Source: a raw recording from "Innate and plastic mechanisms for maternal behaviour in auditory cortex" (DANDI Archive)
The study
Mouse pups away from the nest emit ultrasonic distress calls, and virgin females can learn to retrieve them while co-housed with a mother and litter. The authors imaged calcium in excitatory or inhibitory neurons of female auditory cortex during pure tones, recorded pup calls and calls morphed in tempo, to ask how much call sensitivity is innate and how experience and oxytocin shape it.

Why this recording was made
It is one of many, collected to compare responses across cell types, sounds and pup experience. This C57BL/6 female was a co-housed, pup-experienced virgin. Left auditory cortex was imaged in vivo by two-photon microscopy; a calcium indicator (type not recorded) in inhibitory neurons brightens as calcium rises with firing. Pup calls with changed intervals between syllables were played; sound times are not stored. One grey panel, 232 frames, about 0.256 s apart, 0-59.14 s of clip time; an excerpt from raw frames 575-808 of 2020. Running mean of 3 frames (0.8 s), so brief events are blurred in time; light smoothing, fixed contrast, gamma 0.7. No motion or bleaching correction; scale not recorded; view may be rotated or mirrored. Not chosen for its content; may be uneventful.

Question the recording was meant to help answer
Do auditory cortex inhibitory neurons change their calcium signal while tempo-morphed calls are played, and if so, which cells and when?

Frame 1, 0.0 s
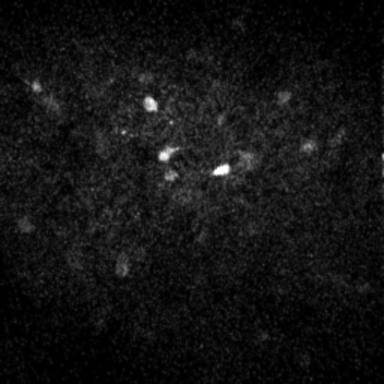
These are GABA-releasing interneurons in the auditory cortex of a virgin female that has lived with a mother and litter. In cortex generally, interneurons are a minority scattered among excitatory cells. Sound-driven input from thalamus and neighbouring cortex makes them spike, calcium enters through voltage-gated channels, and the GABA they release limits how strongly and how long excitatory cells fire. That timing control could help set which call tempos the cortex accepts, which is why calls with altered intervals between syllables are being played. The indicator follows calcium, so it rises with firing but outlasts individual spikes.

At the start, the labelled population is sparse and very uneven. Three somata near the centre of the field stand out: a rounded one, one with a tapering process that is probably a proximal dendrite, and a compact, elongated one that is brightest of all. Around a dozen others are faint, including one just beside the process-bearing cell, and small bright puncta are probably neurites crossing the plane. A single frame cannot separate high calcium from heavy indicator expression, a filled or unhealthy cell, or better focus. The bright cells may therefore be active or simply bright at rest; only changes over time, cell by cell, will tell.

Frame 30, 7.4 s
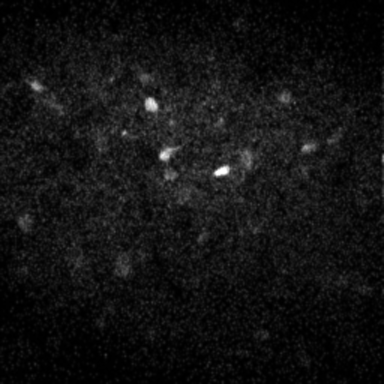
The inhibitory network starts slightly active and quietens, with one small swell near the end. The meshwork of labelled neurites between the somata (neuropil) pools calcium from many interneurons; its signal drifts down by about a tenth over five seconds, then regains that much at about 7 s. The faint cell beside the process-bearing one fades by about a third over the first four seconds, as expected if earlier firing were decaying. The rounded soma ends near its starting level and the other two bright ones somewhat lower, so none gives a clear response.

Two brief departures look like movement. Near 1.3 s and again near 6.7 s, the brightest cell and the process-bearing cell dim together, their outlines change, and the neurite puncta almost vanish; both recover within about a second. At 1.3 s the brightest cell's faint neighbour also looks longer and sharper, and at 6.7 s the brightest cell becomes a narrow wedge. The brain probably moved briefly through the focal plane, exposing other slices of the same cells, so I would not count these dips as inhibition.

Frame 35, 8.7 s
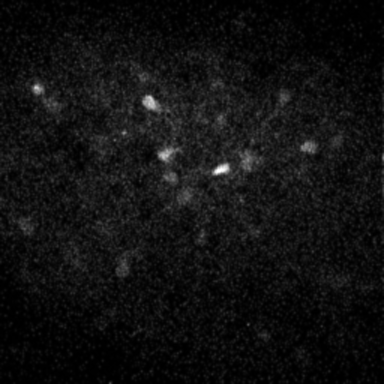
The interneurons show no call-evoked rise, and the small swell in the labelled neuropil subsides, losing about a sixth of its signal over this second. The rest of the change looks like tissue shifting in depth, so that different parts of the same cells lie in the imaged plane. From about 8.2 s the rounded cell lengthens, and by 8.7 s the process-bearing cell dims, its tapering dendrite blurs into the soma, and the brightest cell weakens slightly. Meanwhile its faint neighbour broadens from a narrow streak into a rounder body, and the cell below the process-bearing one becomes more clearly rounded. The elongated profile far to the left also breaks up into two rounder spots.

Firing would change a soma's brightness without redrawing its outline, whereas all these cells change shape within the same half-second or so. Small movements of the animal are a likely cause. Opposite brightness changes could also reflect some cells firing more while others are inhibited, but a small response of that kind could not be separated from the movement here.

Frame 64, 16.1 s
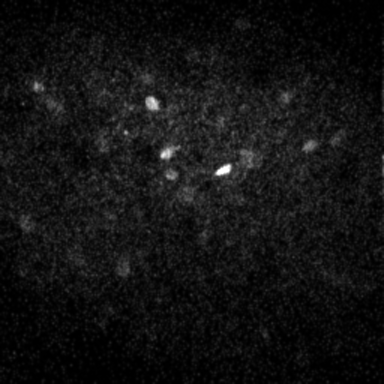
The interneurons still show no calcium transient that stands apart from tissue movement. The brightest cell and the process-bearing cell weaken together around 12.3 s and again near 14.8 s, recovering by 13.6 s and 16.1 s. Each time their outlines change too: the tapering dendrite softens and then sharpens, and the rounded cell switches between round and elongated. Repeated excursions that reverse this way fit small movements of the brain through the focal plane better than repeated bursts of firing or inhibition.

The faint cell beside the process-bearing one is more informative about condition. At times it appears as a ring with a darker centre, as expected when the indicator fills the cytoplasm but is kept out of the nucleus. Its dimness therefore probably reflects low resting calcium or modest expression in an intact cell. The brightest soma shows no such dark centre, so indicator may have entered its nucleus, although a slice missing the nucleus, or saturation, would look the same.

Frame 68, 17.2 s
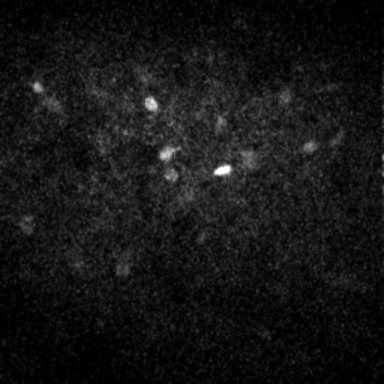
The inhibitory network becomes active together. The labelled neuropil brightens steadily across most of the field, by nearly a third in one second, and two individual profiles climb with it: the faint, elongated one above the brightest cell nearly doubles, and the cell below the process-bearing one gains about a quarter. This is probably a shared rise in calcium as many interneurons fire. A focus change is a poor explanation, because the process-bearing cell keeps its dendrite, the other bright somata keep their outlines, and a slide through depth should lose as much neurite signal as it brings in. The dark margins of the field stay dark, so the whole image has not simply been brightened.

The rounded and process-bearing somata barely change, so the recruitment is selective, or their indicator is already near its ceiling. A pup call could have driven this, but so could a spontaneous or arousal-related burst.

A faint cell near the far-left edge opens into a ring, probably because the plane crosses its indicator-free nucleus, which suggests an intact cell.

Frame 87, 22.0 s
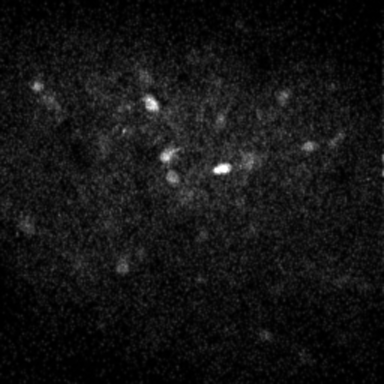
The shared calcium rise reaches a plateau and then decays, the clearest activity so far. The labelled neuropil stands about two-thirds above its level before the event from 18 to 20 s, then loses about two-thirds of that gain by 22.0 s. The cell below the process-bearing one brightens to more than twice its earlier signal by 17.9 s, and the profile above the brightest cell to about three times; both keep their position and size at the plateau, as a calcium rise would, and both are dimmer by 22.0 s. In striatal cholinergic interneurons the neuropil signal was interpreted as the summed recruitment of many cells (PMC6338468), which would suit this slow, widespread change.

The process-bearing soma hardly joins in, the rounded one rises modestly, and the brightest is too near the top of the display to judge. A few seconds of sustained firing, or repeated bursts, probably underlie the plateau. Whether a call started it is unknown.

A small movement overlies the decay near 21.2 s, when the brightest cell dims to a wedge and the puncta blur; by 22.0 s it is compact again.

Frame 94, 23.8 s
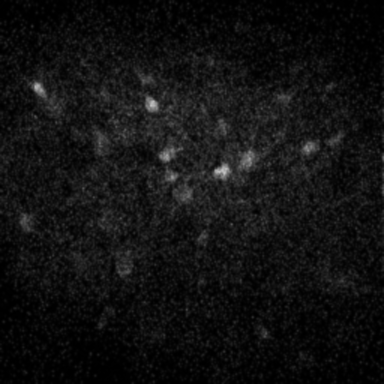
The shared calcium rise finishes draining away: the labelled neuropil falls back close to its earlier level, and the profile above the brightest cell keeps dimming. The larger somata hold fairly steady until about 23.3 s, then the tissue shifts in depth. Within about half a second the brightest cell dims and becomes ragged, the process-bearing cell and the one below it weaken and lose definition, and the rounded cell fades. Over the same moments the brightest cell's faint neighbour grows into a clear soma, a broad pale cell body emerges below the process-bearing pair, and the far-left elongated profile brightens.

Call-driven firing in the neighbour, with inhibition of the others, could give opposite changes. However, the neuropil does not rise with it, unlike the event that has just ended, and the same pairing appeared near 8.2 s, so a repeated movement to a similar depth is likelier. A dim soma in the lower left shows a clear ring around 23.3–23.6 s, as expected if the plane crosses its indicator-free nucleus, which suggests another intact cell.

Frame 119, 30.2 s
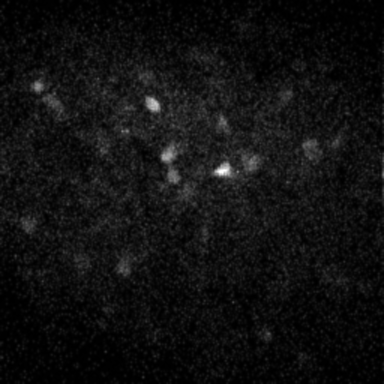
The interneurons return from the depth shift and then probably fire together once more, weakly. By 24.8 s the brightest cell is again compact, the process-bearing cell has its dendrite back, and the brightest cell's neighbour has faded, outline and all, which supports movement at 23.3–23.8 s.

From about 26.9 s the labelled neuropil rises by a fifth and peaks near 28 s. The profile above the brightest cell roughly doubles in step, without changing position, and has lost most of the gain by 29.2 s. The cell below the process-bearing one brightens too, peaking about half a second later. These are the two that responded most strongly in the larger event at 16–20 s, so a smaller shared calcium rise is the best reading. A slight wobble at 27.7–28.2 s, which breaks up the process-bearing cell's dendrite, may add to it. The three bright somata hold nearly steady.

At 30.2 s the plane probably shifts again: the dendrite blurs into its soma, the cell below dims and loses definition, and the soma far to the right of the brightest cell broadens and dims.

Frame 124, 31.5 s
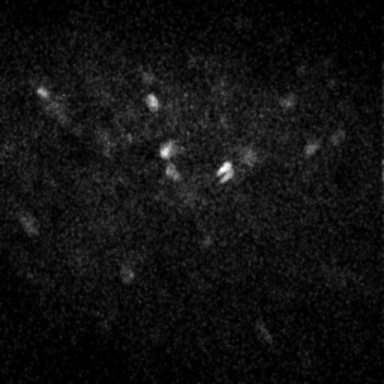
The inhibitory network is quiet: the labelled neuropil stays flat near its lowest level, while the cells begin to be jolted by movement. The brightest cell fills out by 30.7 s, narrows into a slanted wedge at 31.0–31.2 s, then appears as two parallel lobes at 31.5 s. Firing cannot split a soma. The far-left and lower-right cells are stretched in a similar direction at that moment, so the tissue has probably moved sideways between successive scans, and averaging neighbouring frames shows the same soma in more than one place.

The faint profile above the brightest cell fades after 30.2 s. That may be the last of its calcium decay from 28 s, but it also shrinks, so loss of focus probably contributes. At 31.0–31.2 s the process-bearing cell's short extension curves along a dark, round gap beside the pair, probably an unlabelled cell body or small vessel. Its soma is brighter at 31.5 s, but its shape changed too, so this is not secure evidence of firing.

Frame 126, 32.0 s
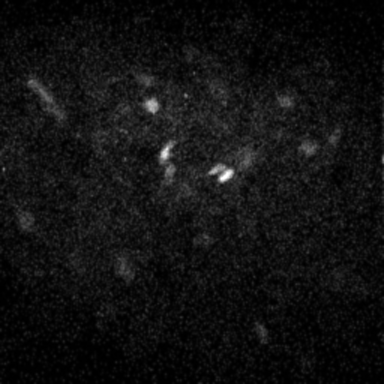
The interneurons are still being displaced, with no calcium rise: the labelled neuropil stays flat. In the brightest cell, the upper lobe is stronger at 31.5 s. By 31.7 s the lobes join into a C with the lower side brighter, and by 32.0 s they are separate again, the one toward the faint neighbour still brightest. Firing could not redraw one soma this way. Copies of a single compact soma, displaced between scans and blended by the averaging, account for these shapes best, so they say little about whether the nucleus holds indicator.

The process-bearing cell, meanwhile, narrows to a thin, curved profile with no obvious second copy. That suggests that it also changes depth, or that movement during the scan distorts different parts of the field differently.

The far-left profile changes from a bright-ended streak into a slim, straight process. It could be a dendrite lying in the plane, but the lower-right cell is also drawn out, so smearing is as likely. The rounded cell becomes rounder and slightly dimmer at the same time, so its dimming is not secure evidence of inhibition.

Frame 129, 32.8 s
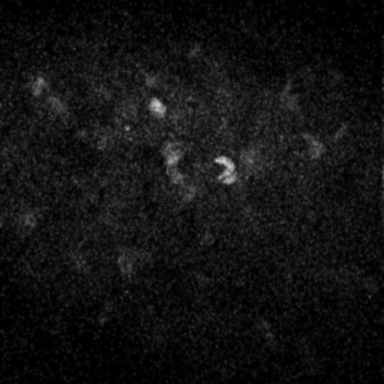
The interneurons are being carried sideways and through the focal plane, while the labelled neuropil begins to brighten, by about a tenth. That could be the start of a shared calcium rise, though with this much movement I would not rely on it yet. The cells barely change until 32.3 s. By 32.8 s, the rounded cell and process-bearing pair have moved in the same direction, the process-bearing cell has become broad and pale, and the cell below it has lengthened. Inhibition could dim a soma, but would not shift and reshape its neighbours. The pale cell body below the pair also becomes clearer, as it did near 23.3 s, suggesting a similar depth.

The brightest cell's lobes give way to three parts at 32.5 s and a thick C at 32.8 s. Both are best read as one compact soma caught in different positions in successive scans, drawn out further by movement during each scan. The C is therefore not good evidence for a cytoplasmic rim. The far-left profile becomes two rounder spots again, so my dendrite reading is less secure.

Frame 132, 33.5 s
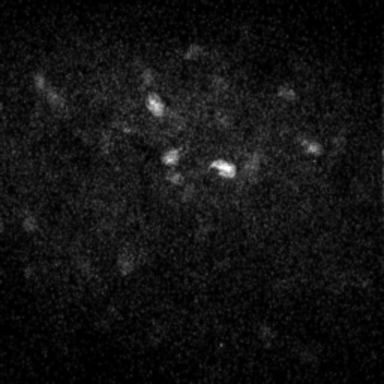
The interneurons are partly returning toward their earlier profiles, and several carry more signal, but movement prevents a secure reading. By 33.3–33.5 s the rounded cell, the brightest cell and the soma far to its right have each gained in total, not just in sharpness. A shared burst of firing could do this, yet the labelled neuropil hardly changes over these moments, so a new depth through the same somata is at least as likely.

By 33.0 s the process-bearing cell has tightened from a broad, pale patch into a bright, compact soma. Alone, that could pass for a calcium rise, but the cell below it simultaneously contracts into a small ring, probably cytoplasm around its indicator-free nucleus, then loses that centre by 33.5 s.

The brightest cell's C breaks into a large upper and small lower piece at 33.0 s, becomes one body by 33.3 s, and shows a short, tapering extension by 33.5 s. As the separate positions of the soma leave the averaging window the pieces would merge in just this way, so no nuclear rim or neurite is needed to explain them.

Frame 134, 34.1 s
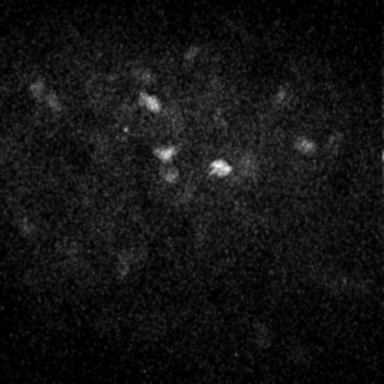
The interneurons still show no call-evoked rise that stands apart from movement, although the labelled neuropil creeps up slightly. The rounded cell, the process-bearing pair, the brightest cell and the soma far to its right all shift the same way, as a moving piece of tissue would. The rounded cell shows it most plainly: it is drawn out to nearly twice its usual length at 33.8 s and has a fainter shoulder at 34.1 s, as if one soma were seen in two places.

The process-bearing soma changes from compact to triangular by 33.8 s, with points at two upper corners, and keeps that form at 34.1 s. These could be the bases of two dendrites, but the extra corner lies in the direction in which the rounded cell is stretched, so a displaced copy is likelier. The cell below it goes from a small patch through a crescent to a fuller disc; firing could brighten it, but the changing outline favours movement.

The brightest cell's taper is absorbed into a shorter body notched on the side facing the pair, again consistent with displaced copies of one soma.

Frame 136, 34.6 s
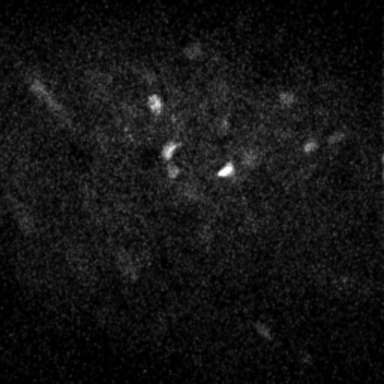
The interneurons are again displaced, and the apparent brightening of the brightest cell is not a calcium rise. That soma changes from a notched body through two slanted lobes at 34.3 s to a small, intense wedge at 34.6 s, but its total signal falls slightly as its peak grows. The light has simply been gathered back into one place. The rounded cell does the same, from two overlapping discs at 34.3 s to one at 34.6 s, and the process-bearing pair and the soma far to the right become more compact while shifting the same way. The labelled neuropil rises only slightly.

The process-bearing soma keeps its process pointing away from the cell below but loses its other corner, so the two-dendrite reading is now weaker still. The dark, round gap beside the pair returns, as at 31.0–31.2 s, suggesting a similar depth.

The far-left spots merge into a straight streak that extends beyond them, which would suit a dendrite. However, the lower-right cell narrows into a parallel streak, so motion distortion remains a strong alternative.

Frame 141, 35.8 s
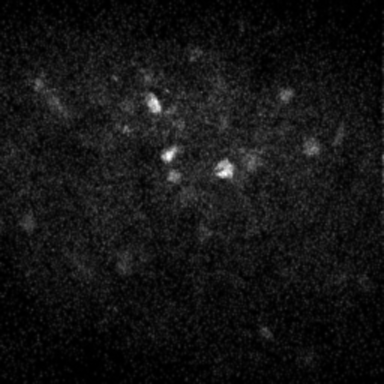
The interneurons stay displaced but fairly steady until 35.3 s, then change outline together within about a quarter of a second, so another step of movement is likelier than call-evoked firing. The brightest cell remains a narrow, intense wedge, then opens by 35.6 s into a larger, less uniformly bright body with a dark notch facing the process-bearing pair, still present at 35.8 s. Falling calcium could dim that soma, but would not enlarge its outline. Two positions of the compact soma blended together explain both the notch and the lower peak, so it is not evidence for an indicator-poor nucleus.

The rounded cell lengthens in the same step, the soma far to the right broadens, and the process-bearing cell draws into a shorter, oblique body. Its faint lower companion brightens only slightly. The labelled neuropil stays well above its level at 31 s, so a shared calcium rise may be building underneath the movement, but no soma shows it securely. The far-left streak separates into two patches by 35.8 s, again weakening the single-dendrite reading.

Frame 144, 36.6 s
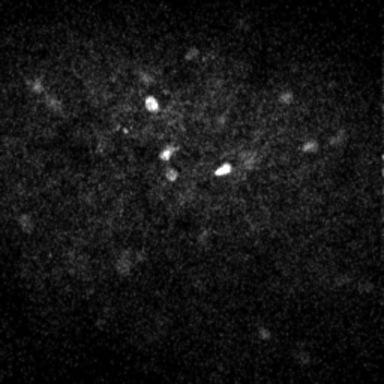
The tissue settles back into place, and as it does the interneurons appear to be more active than before the movement. The labelled neuropil climbs further, to over a third above its level at 31 s. The rounded cell and the process-bearing cell's lower companion each gain about a sixth in total signal, not only in sharpness, so refocusing of the same light cannot be the whole cause. A shared calcium rise is plausible, and in auditory cortex individual inhibitory neurons can be driven up or down by arousal (PMC10216262). A slightly different resting depth could still explain the somata, though less easily the neuropil.

The outlines clearly sharpen as well. The brightest cell keeps its larger body until 36.1 s, losing most of its notch, then contracts into a small, intense, slanted soma by 36.6 s. The rounded cell shortens, the process-bearing cell regains a fine dendrite, its lower companion tightens into a rounder body with a faint rim, and the neurite puncta resolve into two spots. The notch disappears with the blur, as a blend of positions would.

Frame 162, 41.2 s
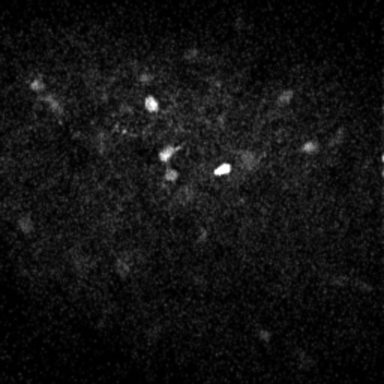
With the tissue now calm, a shared calcium rise peaks and decays. The labelled neuropil is highest at about 37.5 s, over 40% above its level at 31 s, and is most of the way down by 39.7 s. The rounded cell peaks near 37.9 s, about a tenth brighter than at 36.6 s, then loses about a sixth by 39.4 s, in nearly the same position. It stays well above its level before the movement, so part of its gain may be a new depth. The process-bearing cell's lower companion peaks earlier, near 36.6 s, and fades. The profile above the brightest cell, prominent at 16–20 and 28 s, stays dim, so a partly different set of cells is involved.

The rise began while the brain was still moving, so altered arousal is a good candidate, as is a call; nothing here separates them. The process-bearing soma shows no clear trend, and the brightest is too intense to judge.

The process-bearing cell's dendrite is nearly lost at 40.5 s and long and thin at 41.2 s while its soma changes little, so slight refocusing is likelier than dendritic calcium.

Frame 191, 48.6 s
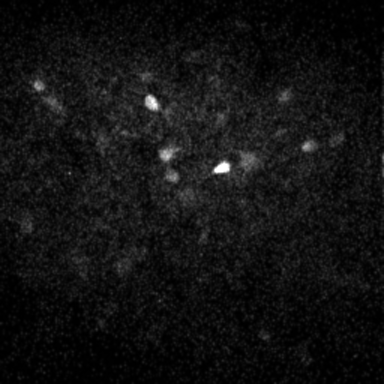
The inhibitory network is close to rest for most of these seven seconds, with a weak shared swell near the end. The rounded cell and the process-bearing cell show no clear rise and decay, and the brightest cell remains a wedge, too intense to reveal a further rise.

From about 47 s the labelled neuropil rises by about an eighth, peaking near 48.4 s. The profile above the brightest cell roughly doubles from a low level, and the process-bearing cell's lower companion also brightens, as both did at 16–20 s. The brightest cell's faint neighbour becomes denser and more compact at 47.4 s, then broader at 48.6 s. Modest shared firing is possible. But by 48.6 s the process-bearing cell's dendrite has blurred, the neurite puncta to its left have nearly vanished and the pale body below the pair is clearer, a combination that accompanied the 23.3 s depth shift. A small drift in depth therefore overlaps any calcium change, and the neighbour in particular is not a secure responder.

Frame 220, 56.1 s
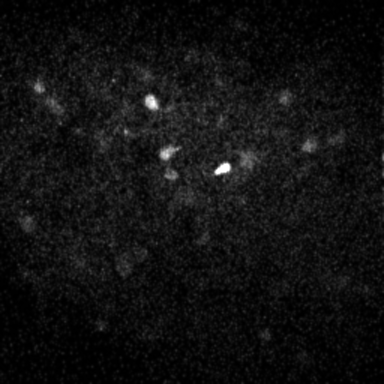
The inhibitory network sinks back to its lowest level of the clip. The weak swell in the labelled neuropil drains over the first three seconds, and the profile above the brightest cell, still modestly bright near 50 s, has faded by 52.8 s. Its lower signal could be calcium decay or a slow change of depth. The cell below the process-bearing pair's upper member also dims gradually, by about a third across the interval. The rounded cell and the process-bearing soma vary only slightly, while the brightest cell is still too intense to reveal a further rise, so no strong burst occurred.

The brightest cell's faint neighbour stays a pale, diffuse disc throughout, more like a resting soma slightly out of focus than a cell that fired near 47–48 s.

Fine structure points to a small return in depth: the neurite puncta reappear by 49.9 s, and by 56.1 s the process-bearing cell's dendrite is thin and sharp again. Its lower companion becomes a shallow cup with a dimmer centre by then, probably cytoplasm beside its indicator-free nucleus. The soma far to the right ends broader and dimmer, so that dimming is not secure evidence of inhibition.

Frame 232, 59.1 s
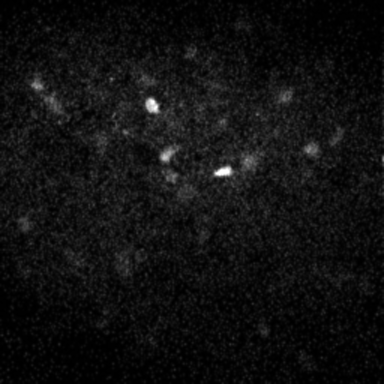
The interneurons end the clip near rest. The labelled neuropil swells by less than a tenth at 57.6–58.1 s and falls again, and no soma follows it clearly. The rounded cell and the process-bearing soma hold nearly steady until 58.6 s. By 59.1 s the brightest cell has flattened, the process-bearing cell's dendrite has merged into a broader taper, and its lower companion is dimmer and less regular. The pale body below the pair becomes clearer at the same time, as at 23.3 and 48.6 s, so another small depth shift is likelier than inhibition of some cells and firing of another.

Across this minute, the clearest activity was the shared rise at 16–23 s, with smaller ones near 28 and 37.5 s. The cell below the process-bearing one and the profile above the brightest cell are the best individual responders. None can be tied to a call: sound times are unknown, movement could hide small responses, and the brightest cell may be saturated. Aligning the images and comparing these rises with call times would be the test.

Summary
Interneurons in auditory cortex release GABA onto excitatory cells and so help set how strongly and how long sound-driven firing lasts. Here three bright somata and about a dozen dim ones lie in a faint meshwork of labelled neurites (neuropil), which pools calcium from many interneurons. The main event is a shared calcium rise: from about 16 s the neuropil brightens, stands about two-thirds above its earlier level at 18–20 s, and is nearly back by 23 s. The cell below the process-bearing one more than doubles and the profile above the brightest cell about triples, both without changing outline at the plateau. Smaller rises follow, peaking near 28 s in the same two profiles and near 37.5 s, when the rounded cell takes part. Movement is a separate process. Brief depth shifts (1.3, 6.7, 12.3, 14.8, 21.2 and 23.3 s) changed outlines, and the 23.3 s shift brought no neuropil rise. Between 30.2 and 36.6 s the tissue was jolted repeatedly; the brightest soma's lobes, C (32.8 s) and notch (35.8 s) are best read as one compact soma in several positions, blended by averaging.

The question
Yes, some inhibitory neurons changed their calcium signal; whether the calls caused it cannot be told, because sound times are missing. The best responders are the cell below the process-bearing one and the profile above the brightest cell, at 16–23 s and again near 28 s, with the rounded cell a candidate near 37–39 s. The process-bearing cell showed no clear response, and the brightest cell may be saturated. The large rise is slow and field-wide, so it could be call-driven, spontaneous or arousal-related. Another recording from this mouse, with prototypical and non-prototypical calls, shows a neuropil swell of similar size, so such rises are not specific to tempo-morphed calls. Weak or brief responses could still be hidden by averaging and movement.

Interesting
1. Recruitment is selective: at 18–20 s two profiles rise strongly while the process-bearing soma barely changes, and near 37.5 s a partly different set takes part. This could reflect interneuron subtype, tuning or indicator ceiling. The 16–23 s difference is clear; the 37.5 s one is less secure, as movement had just ended. Call times, subtype staining and motion-corrected recording would test it.

2. Resting signal differs greatly between interneurons: the brightest soma is still intense at 59.1 s while most stay dim. In injured brain slices, neurons filled with indicator did not join network activity (PMC11232372), so a filled cell would be one explanation, alongside strong expression or sustained firing. The C shape does not settle this. A still, high-resolution depth stack with a nuclear stain would help.

3. Movement clusters at 30–36 s, and the neuropil climbs from about 32 s to its 37.5 s peak. A change in arousal could link them; in auditory cortex, arousal shifts raise activity in some somatostatin interneurons and lower it in others (PMC10216262). The link is a guess, since the larger 16–23 s rise came without comparable movement. Body video, pupil size and sound times would test it.

